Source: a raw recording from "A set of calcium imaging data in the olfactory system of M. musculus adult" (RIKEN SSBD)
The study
In vivo two-photon GCaMP imaging of sensory neurons, their axon terminals in olfactory bulb glomeruli, and mitral/tufted (M/T) cells, comparing activity during nasal airflow and during odors at several dilutions.

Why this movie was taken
It is one trial of a valeraldehyde and benzaldehyde concentration series, collected to compare odors and dilutions. Here the label 'Var300' is read as valeraldehyde 1:300. The mouse is alive and tracheotomized, with artificial sniffing at one cycle per 0.6 s (inferred). GCaMP3, brighter when calcium rises, is in M/T cells; that these are dendrites in glomeruli is inferred. Both panels show the same 509 x 24 µm strip (0.66 µm per pixel, enlarged 3x). Top: fluorescence, fixed contrast, lightly smoothed. Bottom: dF/F against the mean of 48-53 s: black no change, red +30%, yellow +80%, white +150% or more, blue -25%, cyan -50%. The 207 frames, 0.106 s apart, each average 3 scans and cover 48.0-69.8 s of a 73 s recording. Stimulus times were not recorded; odor onset at about 55 s is inferred from sampled trials of the series, and offset is unknown. The 4 µm blur in dF/F limits fine detail; detector offset was not subtracted, and motion and bleaching are uncorrected.

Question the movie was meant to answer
Does M/T cell fluorescence change around odor presentation at this dilution and, if so, where along the strip, when, in which direction, and with any relation to the sniff cycle?

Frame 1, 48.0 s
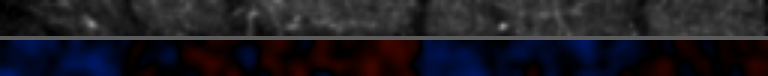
The mitral and tufted (M/T) cells, the output neurons of the olfactory bulb, are at rest in clean air, about 7 s before the inferred odor onset. Each sends a primary dendrite into one glomerulus, where its tuft receives glutamate from sensory neurons that share one odorant receptor. Periglomerular and short-axon cells adjust that input, so an odor can excite some glomerular units and suppress others. Sensory neurons also respond to airflow itself, so each artificial sniff can pace M/T firing before any odor arrives. GCaMP3 reports the resulting dendritic calcium, which lags and smooths the spiking.

The strip crosses several patches of finely textured neuropil, probably dendritic tufts of neighboring glomeruli, separated by darker gaps that may be periglomerular borders or vessels. Bright spots and thin processes are probably dendrites cut at different angles. Calcium lies close to its resting mean, slightly above it in one central patch and slightly below it just across a dark gap. Neighboring units may therefore sit at different phases of the sniff cycle, but one frame cannot separate this from noise or brain motion. The trial asks whether valeraldehyde at 1:300 raises or lowers calcium in particular units, and whether any change follows the 0.6 s sniff.

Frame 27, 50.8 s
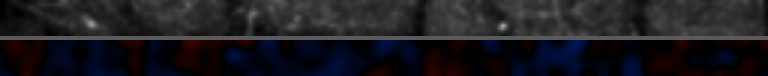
The M/T dendrites are still at their clean-air baseline, with no lasting rise or fall, but each artificial sniff already moves their calcium. The bright-dendrite unit at one end of the strip rises and falls about every 0.6 s, by roughly 6% either side of its mean, with peaks near 48.2, 49.4, 50.0 and 50.6 s. The branched-dendrite neuropil beyond the central gap follows it at about 4%. The central patch swings by 3-4% almost half a cycle away, so neighboring units sit at different sniff phases. Airflow-driven sensory input could set this; in other work, tufted and mitral cells of anesthetized mice also lock to different sniff phases [PMC7378796].

One tuft, between the bright-dendrite unit and the central patch, fires a single larger event: its calcium rises about 11% at 49.5 s and is back at its mean by 49.8 s, probably one stronger burst of spontaneous or airflow-driven input. The dendrites hold their lateral positions, although slight motion in depth cannot be excluded as a contributor. An odor response must outlast or exceed these swings.

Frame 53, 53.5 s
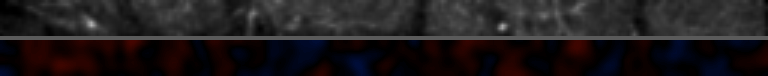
The M/T dendrites still show no lasting change before the inferred odor, and the sniff rhythm continues unchanged. The bright-dendrite unit peaks near 51.2, 51.8, 52.4 and 53.0 s, with troughs between, each swing staying below about 10%. The branched-dendrite neuropil peaks at nearly the same moments, while the central patch peaks in their troughs, near 51.5, 52.1, 52.7 and 53.3 s. The far end barely moves, so the rhythm is not a brightness change shared by the whole strip.

Airflow-driven sensory input probably contributes, with the central patch at another sniff phase or inhibited when its neighbors are driven. All pixels of the bright-dendrite unit brighten together, unlike a sideways shift, which would brighten one edge of a dendrite and dim the other; periodic motion in depth could still add to it. The unit across the dark gap has one small event of its own, about 9% at 52.4 s, gone by 52.7 s. These swings set the size and timing that an odor response must exceed.

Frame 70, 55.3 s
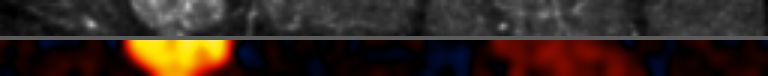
One glomerular unit has just been strongly excited: its M/T tuft was within a few percent of baseline at 55.1 s, about 20% up at 55.2 s and nearly 80% up by 55.3 s throughout its rounded, roughly 60 µm profile. The timing fits the inferred odor onset. Sensory neurons sharing a valeraldehyde-sensitive receptor probably fired together on one inhalation, and their glutamate depolarized the tufts, opening NMDA receptors and voltage-gated calcium channels. In other work, sister M/T cells amplify such input through gap junctions and shared glutamate, which could explain the uniform rise. The neighboring bright-dendrite unit stays near its mean, and the dendrites hold position, so motion is an unlikely cause.

The branched-dendrite neuropil rises more weakly, by about 12%. Its sniff-timed baseline peaks, near 53.5, 54.1 and 54.7 s, reached only about 5%, and the new rise falls on the next expected peak but is larger. Whether it is an odor response depends on the next cycles.

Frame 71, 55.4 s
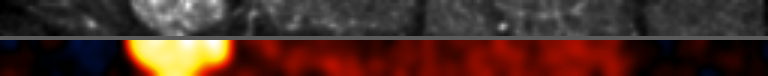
The excited tuft is still loading calcium: within 0.1 s its rise grows from about 80% to nearly 120% across the whole profile. Sensory input, or the M/T depolarization it triggered, has probably continued, although GCaMP3's slow rise means spiking may already have peaked.

The central patch now joins in. It was at its mean at 55.3 s and has risen by about 14%, as has the neuropil just across the dark gap, from slightly below its mean to about 13%, while the branched-dendrite neuropil edges up to about 16%. These tufts begin about 0.2 s after the first, perhaps from receptors less sensitive to the odor or from a later sniff phase. Scattered light from the bright tuft is a poor explanation, because the rise is not strongest beside it.

The far end stays near its mean, which argues against a strip-wide brightness change. The bright-dendrite unit dips by only about 2%, well within its clean-air sniff cycle, so it gives no sign of inhibition yet.

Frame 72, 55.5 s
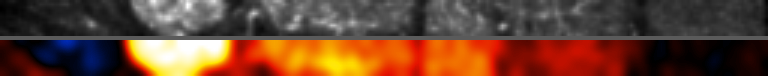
The odor-evoked excitation is spreading to a second group of M/T tufts, which began about 0.2 s after the first. In one frame interval the central patch climbs from about 14% to 60% above its mean, and the neuropil just across the dark gap from about 13% to 50%. In other work, more weakly driven glomeruli often respond later within a sniff, so their receptors may be less sensitive to valeraldehyde, but onset order alone cannot show how strongly they will be driven. Much of the leading tuft is now at or near 150%, the top of the scale, so any further rise there is hidden.

The branched-dendrite neuropil stays near 20%, with a sharp step at its edge with the climbing neuropil beside it. The two are therefore probably separate glomerular units with different input.

The bright-dendrite unit, next to the leading tuft, averages only about 4% below its mean, with patches 10-18% below. Its sniff-timed trough falls at this moment and reached a similar average depth in clean air, so this dip alone is not evidence of lateral inhibition; it would have to persist through the next peaks. The far end unit remains unresponsive.

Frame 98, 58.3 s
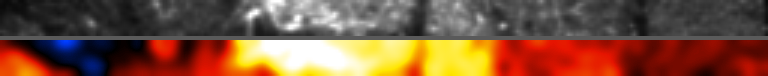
The glomerular units now follow different time courses. The leading M/T tuft peaks about 170% above its mean at 55.8 s, fades from about 56.4 s and has dropped to under 20% by 58.3 s. The central patch and the unit across the gap rise more slowly but further, to about 180-190% near 56.5 s; the central patch still holds about 150%, while the unit across the gap has fallen to about 90%. Late onset here did not mean weak drive.

Decay in one tuft beside a sustained response in another argues against odor offset as the only cause. In the 1:8100 trial of this series the leading tuft keeps responding for several more seconds, so its early collapse at 1:300 is probably concentration-dependent. In other work, glutamate input to M/T cells also changes from sniff-by-sniff to strongly adapting at higher concentration [PMC8059884]; sensory adaptation or inhibition of the terminals could do this.

Sniffs still show in unsaturated neuropil: that at the bright-dendrite end of the strip, up to about 70% near 56.7 s, swings every 0.6 s, as do the branched-dendrite neuropil, near 20%, and the far end, which gains about 15%. Two spots near the bright dendrite stay about 10-15% below their mean through several sniffs, with deeper centers, so they are probably suppressed, by inhibition or reduced input.

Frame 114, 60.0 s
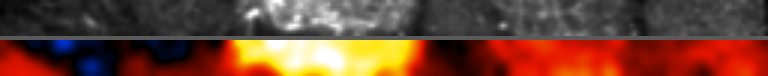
The M/T tuft across the dark gap from the central patch shuts down, while the central patch stays strongly active. The tuft's calcium drops from about 90% to 50% above its mean by 58.6 s, pauses there for one sniff, then reaches about 30% at 59.1 s, 16% at 59.4 s and nearly baseline by 60.0 s. Its drive has probably fallen sharply, and the pause falls where a weak sniff-timed input would be expected.

The two units rose together but end separately, split at the gap, so they are distinct glomeruli with different adaptation or inhibition. The central core now dips and recovers within single sniffs, to about 130% at 59.5 s and back to nearly 150% at 59.8 s; it must still be receiving drive, so the odor may still be present.

The branched-dendrite neuropil rises and falls between about 22 and 34% with each sniff, and the far end creeps up to about 24% in the same rhythm. The former leading tuft decays from about 16% to within 3% of baseline. The two low spots near the bright dendrite persist on average, nearly vanishing at single sniff peaks such as 59.6 s, which fits suppression riding on their ordinary sniff cycle.

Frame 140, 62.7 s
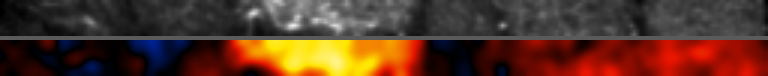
The glomerular units change together just after 61 s, as if the sensory drive has weakened. In the central M/T tuft the sniff swings deepen abruptly: calcium ranges between about 115 and 145% before 61.1 s, then falls to 74% at 61.5 s, recovers to 118% at 61.7 s and keeps cycling every 0.6 s between about 65 and 115%. In the same second, neuropil at the bright-dendrite end loses its remaining 25% rise, the low spots near the bright dendrite return most of the way to their mean, and the branched-dendrite neuropil passes its 37% peak. In other trials of this series several excited units also collapse near 61.2 s, so the odor probably ended at about this time, roughly 6 s after it began.

The central tuft keeps responding to each sniff, so lingering odor or slow sensory deactivation may still drive it, with calcium partly clearing between volleys. The recovery of the low spots as the drive falls supports odor-linked suppression, though it does not show whether inhibition or reduced input caused it.

The tuft across the gap slips slightly below baseline, and the former leading tuft stays silent. The far-end unit peaks near 34% at 62.3 s, showing that slow, late excitation can outlast early responses.

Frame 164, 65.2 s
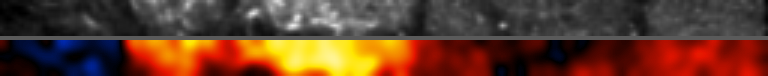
The M/T tuft that led the odor response is excited again, and its activity builds sniff by sniff. After staying within a few percent of baseline, it peaks at about 10% at 64.1 s, 27% at 64.6 s and 50% at 65.2 s, falling between, across its original rounded profile. Each inhalation is therefore recruiting more of the same sensory input or sister cells. The unit across the dark gap, which had also shut down early, joins from 64.6 s at about 13%.

This return comes about 9 s after the first response and about 3 s after the shared fall near 61.2 s. Sensory neurons that had adapted to strong odor may be recovering while odor still lingers; an off response or rebound from inhibition is also possible. Neither the 1:8100 valeraldehyde trial nor three benzaldehyde trials show this tuft returning, so a fixed second delivery of odor is less likely.

The central tuft still cycles every 0.6 s, but its peaks sink from about 110% to 95% and its troughs from 67% to 50%. The branched-dendrite neuropil sinks below 10%. The bright-dendrite unit dips about 5% as the tufts peak, the same size and half-cycle offset from the central tuft as in clean air, so it gives no evidence of new lateral inhibition.

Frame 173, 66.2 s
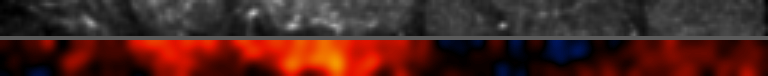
The M/T tufts are now strongly paced by the sniff. The re-excited leading tuft swings from about 50% at 65.2 s to 23% at 65.6 s, 65% at 65.9 s and 26% at 66.2 s, and the central tuft from about 95% to 48%, 84% and 42% at nearly the same moments. The troughs are one sniff apart, so the swings are sniff-locked.

Sniff-timed glutamate volleys, with calcium partly clearing between them, probably produce this. A halving in about 0.3 s is compatible with GCaMP3, which releases calcium with a half-time near 0.13 s at body temperature [PMC4630588]. The leading tuft swung by only about 2% in clean air, and then nearly opposite to the central tuft rather than with it, so an unchanged cyclic brain motion would not easily explain swings of nearly 20%.

The bright-dendrite unit brightens in both troughs, as it did in clean air and by about as much, so its opposition neither shows lateral inhibition by these tufts nor proves that motion enlarges them. The leading tuft's renewed excitation is still growing, its peaks higher than a sniff earlier, while the central tuft's peaks fall: the two glomeruli are being driven differently by the same sniffs.

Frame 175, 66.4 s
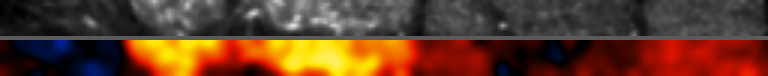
The M/T tufts enter another sniff cycle, and the re-excited leading tuft is not yet running down. From the 66.2 s trough it climbs through about 40% at 66.3 s to 67% above its mean, slightly above its 65.9 s peak. The central tuft climbs with it, from about 42% to 82%, just below its last peak. Both are probably receiving another sniff-timed volley of sensory glutamate, and a rise over 0.2 s is within what GCaMP3 showed at the first response.

The weakly active units join at the same moment: the tuft across the dark gap goes from about its mean to 17% above, and the far end from about 12% to 22%. In clean air these two swung by only 1-2%, at other phases of the sniff, so their larger, aligned swings now more likely report odor-driven input than motion alone. The bright-dendrite unit again moves the opposite way, to about 4% below its mean with patches near 15%, which is its usual sniff trough. The branched-dendrite neuropil stays within about 5% of baseline, so the whole strip does not brighten.

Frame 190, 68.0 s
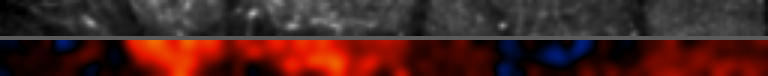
The leading and central M/T tufts are still driven at every sniff, and their low level at 68.0 s is mostly a sniff trough. The leading tuft peaks at about 74% at 67.1 s and 76% at 67.7 s, above its 67% at 66.5 s, and then loses half within 0.3 s, compatible with GCaMP3's release of calcium once a volley ends.

Compared at matching phases, the leading tuft holds or still strengthens: its troughs, about 33-38%, are also no lower than near 66 s. Its late drive has thus lasted several sniffs. The central tuft is waning instead, with peaks falling from about 82% to 76% and 74%, and troughs from about 41% to 35% and 31%. Receptor adaptation, inhibition or falling odor could each explain that.

The tuft across the gap cycles with them, between about 5 and 20%. The bright-dendrite unit is again lowest at the tuft peaks and above or near its mean in troughs, as in clean air. Branched-dendrite neuropil, once 20-30% up, has returned to baseline on average, with patches about 10% below it, so that excitation has ended; bleaching or inhibition could explain the undershoot.

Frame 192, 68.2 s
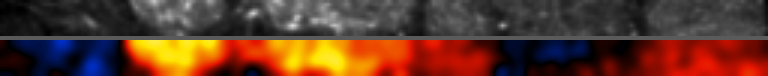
The M/T tufts begin another sniff-locked rise, on schedule about 0.5 s after the 67.7 s peak. The leading tuft climbs steadily through 68.1 s, from about 35% to 73% above its mean, and the central core from about 31% to 69%. Inhalation probably delivers a fresh glutamate volley to both. The leading tuft therefore still shows no clear waning, while the central tuft remains below its 66.4 and 67.7 s peaks, although it may still be climbing.

The weakly active units join: the tuft across the dark gap rises from about 7% to 22%, and the far end from 13% to 23%. The narrow gap itself brightens too, where few dendrites are visible, which is expected from light and map blur spilling over from the tufts on either side. The bright-dendrite unit falls about 8% below its mean, with patches near 20%, its usual trough while the tufts peak. The branched-dendrite neuropil barely changes, so a strip-wide brightness shift is unlikely.

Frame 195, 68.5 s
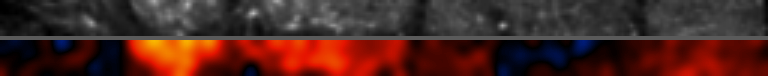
The M/T tufts pass the peak of this sniff cycle and are falling again. The leading tuft holds at about 74% above its mean through 68.3 s, then slips to about 46% by 68.5 s. The peak comes about 0.6 s after the last one, as expected if each inhalation delivers a glutamate volley and calcium partly clears before the next.

The central tuft already eases at 68.3 s and drops to about 32%. It therefore peaked at 68.2 s, near 69%, below the 74% at 67.7 s and 82% at 66.4 s. Its peaks as well as its troughs are sinking, which strengthens the case that its drive is waning while the leading tuft's persists.

The tuft across the gap returns to about 9%, and the far end to about 14%, so these weaker units share the timing of the strong ones. The bright-dendrite unit recovers to just above its mean, repeating the half-cycle offset it showed before any odor; the pattern is therefore poor evidence for inhibition by the active tufts.

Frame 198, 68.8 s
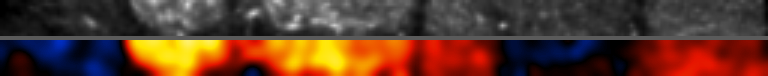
The M/T tufts bottom out near 68.6 s and enter another sniff-locked rise, one 0.6 s cycle after the trough at 68.0 s. The leading tuft climbs from about 40% to nearly 80% above its mean in two 0.1 s steps, so each inhalation probably still brings it a glutamate volley, and its late drive shows no decline.

The central tuft reaches its minimum about 0.1 s before the leading tuft and rebounds from about 32% to 68%. This nearly equals its last peak of 69% and stays well below its 66.4 s level, so its waning is gradual, only a few percent per sniff.

The tuft across the gap rises from about 8% to 23%, and the far end from 14% to 22%. The bright-dendrite unit drops to about 7% below its mean at the same time, its ordinary sniff trough, while the branched-dendrite neuropil stays slightly below baseline. Units that the odor recruited now rise together, while the unit that was merely cycling in clean air keeps its own phase.

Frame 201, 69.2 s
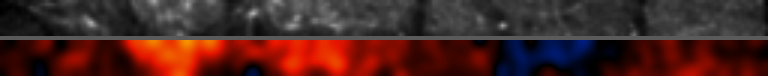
The M/T tufts fall into another sniff trough, about 0.6 s after the one at 68.6 s, as the calcium from the last volley clears. The leading tuft dims only slightly through 69.0 s, then drops from about 72% to 40% above its mean by 69.2 s. Its floor matches the previous trough, so its late drive persists. The central core sinks sooner and further, from 68% to about 30%, slightly below its last trough. That fits slow waning, probably from adaptation, inhibition or fading odor.

The weakly active units fall too: the tuft across the gap from about 23% to 9%, and the far end from 22% to 10%. The bright-dendrite unit again reverses, rising from about 7% below its mean to 9% above it. Because it did the same in clean air, at the same half-cycle offset from the central tuft, release from odor-evoked inhibition is not needed to explain it. The branched-dendrite neuropil stays slightly below baseline and does not rebound, so its small undershoot is not part of that antiphase cycle.

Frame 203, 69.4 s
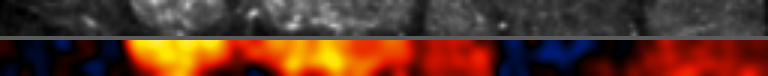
The M/T tufts turn from their 69.2 s trough into another sniff-locked rise, on the 0.6 s schedule, so each inhalation probably still delivers a glutamate volley. By 69.4 s the leading tuft has climbed from about 40% to 72% above its mean, so its late drive persists. The central core goes from about 30% to 61%; it has not regained its 68.8 s level of 68%, although this cycle may not have peaked, so slow waning remains the best reading.

The central tuft is already brightening at 69.3 s, while the leading tuft gains most of its rise in the next step. The central tuft also fell first in the last two cycles, so the two may receive input at slightly different sniff phases or clear calcium at different rates.

The tuft across the gap returns to about 24% and the far end to about 20%. The bright-dendrite unit slips back from about 9% above its mean to near it, on its usual opposite phase. The branched-dendrite neuropil stays slightly depressed.

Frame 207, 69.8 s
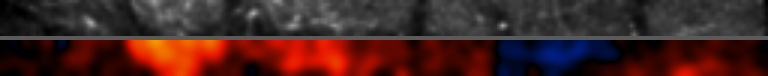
The M/T tufts complete another sniff cycle: they peak near 69.5 s and fall to a trough-like level by 69.8 s, 0.6 s after the last trough, as calcium from the volley clears. The leading tuft reaches about 83% above its mean, its highest late peak, and ends near 42%, about the same floor as before. Its late drive therefore persists, and is still slightly strengthening, to the end of the movie, from an unresolved source.

The central core peaks lower than before, near 64%, again falls first, clearly by 69.6 s, and ends near 27%, its lowest trough. Over the late cycles it runs only about 0.03 s ahead of the leading tuft. Repetition of this order supports slightly different input timing or clearance in the two glomeruli, one waning while the other grows.

The tuft across the gap drops from about 27% to 9%, and the bright-dendrite unit goes from about 4% below its mean to 6% above, the same opposite swing it made in clean air. The branched-dendrite neuropil ends about 4% below its mean, with patches near 13%, leaving suppression, bleaching or displacement possible.

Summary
M/T cells relay odor information from sensory neurons to the brain. Each M/T dendritic tuft normally receives input from one receptor type, shaped by local inhibition, and GCaMP3 reports its calcium. In clean air, 48-55 s, the units already cycled with the 0.6 s sniff, by about 6% or less, some nearly half a cycle apart. Near the inferred odor onset, one tuft rose about 80% by 55.3 s and peaked near 170% at 55.8 s. The central tuft and the unit across the dark gap began about 0.2 s later and reached 180-190%. The courses then diverged: the leading tuft was below 20% by 58.3 s and the unit across the gap near baseline by 60.0 s, while the central tuft stayed active throughout. Near 61.2 s several units changed together, probably because the odor ended. From about 64 s the leading tuft was excited again, growing sniff by sniff to about 83% at 69.5 s, while the central tuft slowly waned. Different sensory drive, adaptation and inhibition probably shaped these courses.

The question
Largely answered for this trial. Fluorescence rises strongly from 55.2-55.5 s in the leading tuft, central tuft and unit across the gap, and by 12-20% in branched-dendrite neuropil. Neuropil at the bright-dendrite end follows, up to about 70%, and the far end rises slowly to about 34% at 62.3 s. Decreases are smaller: spots near the bright dendrite stay 10-12% below their mean from about 55.6 to 61.2 s, and branched-dendrite neuropil ends about 4% low, locally 13%. Sniff coupling is present throughout. In the leading tuft it grows from about 2% in clean air to nearly 20% late, with a changed phase, so calcium rather than unchanged brain motion probably dominates; motion in depth is not excluded. One trial without stimulus times or an air-only control cannot prove odor causation or establish concentration dependence.

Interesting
1. The leading tuft responds twice, from 55.2 and about 64 s, with silence between. At 1:8100 the same tuft responds until about 61 s and does not return. Strong odor may adapt its sensory neurons, which then recover while odor lingers; an off response or rebound is possible. The second rise is certain; its cause is not. Logged valve times, varied odor durations and recordings from sensory terminals would help separate these.

2. The central tuft runs about 0.03 s ahead of the leading tuft in the late cycles, although it rose after it at onset. The glomeruli may receive input at different sniff phases or clear calcium differently. I am moderately sure of the order, less of its cause. Faster imaging, recorded airflow and varied sniff rates would test it.

3. The bright-dendrite unit dips as the tufts peak late in the movie, but it cycled just as much, and at the same offset from the central tuft, before the odor, so this is not lateral inhibition by its neighbor. The sustained dimming of its spots is a better candidate for suppression: it lasts as long as the presumed odor and was not seen in the three benzaldehyde trials examined, although the neighbor was strongly excited there too. Inhibition and reduced sensory input both fit; slow displacement is less likely. Repeated odor and air trials, with glutamate imaging and local GABA receptor block, would test this.

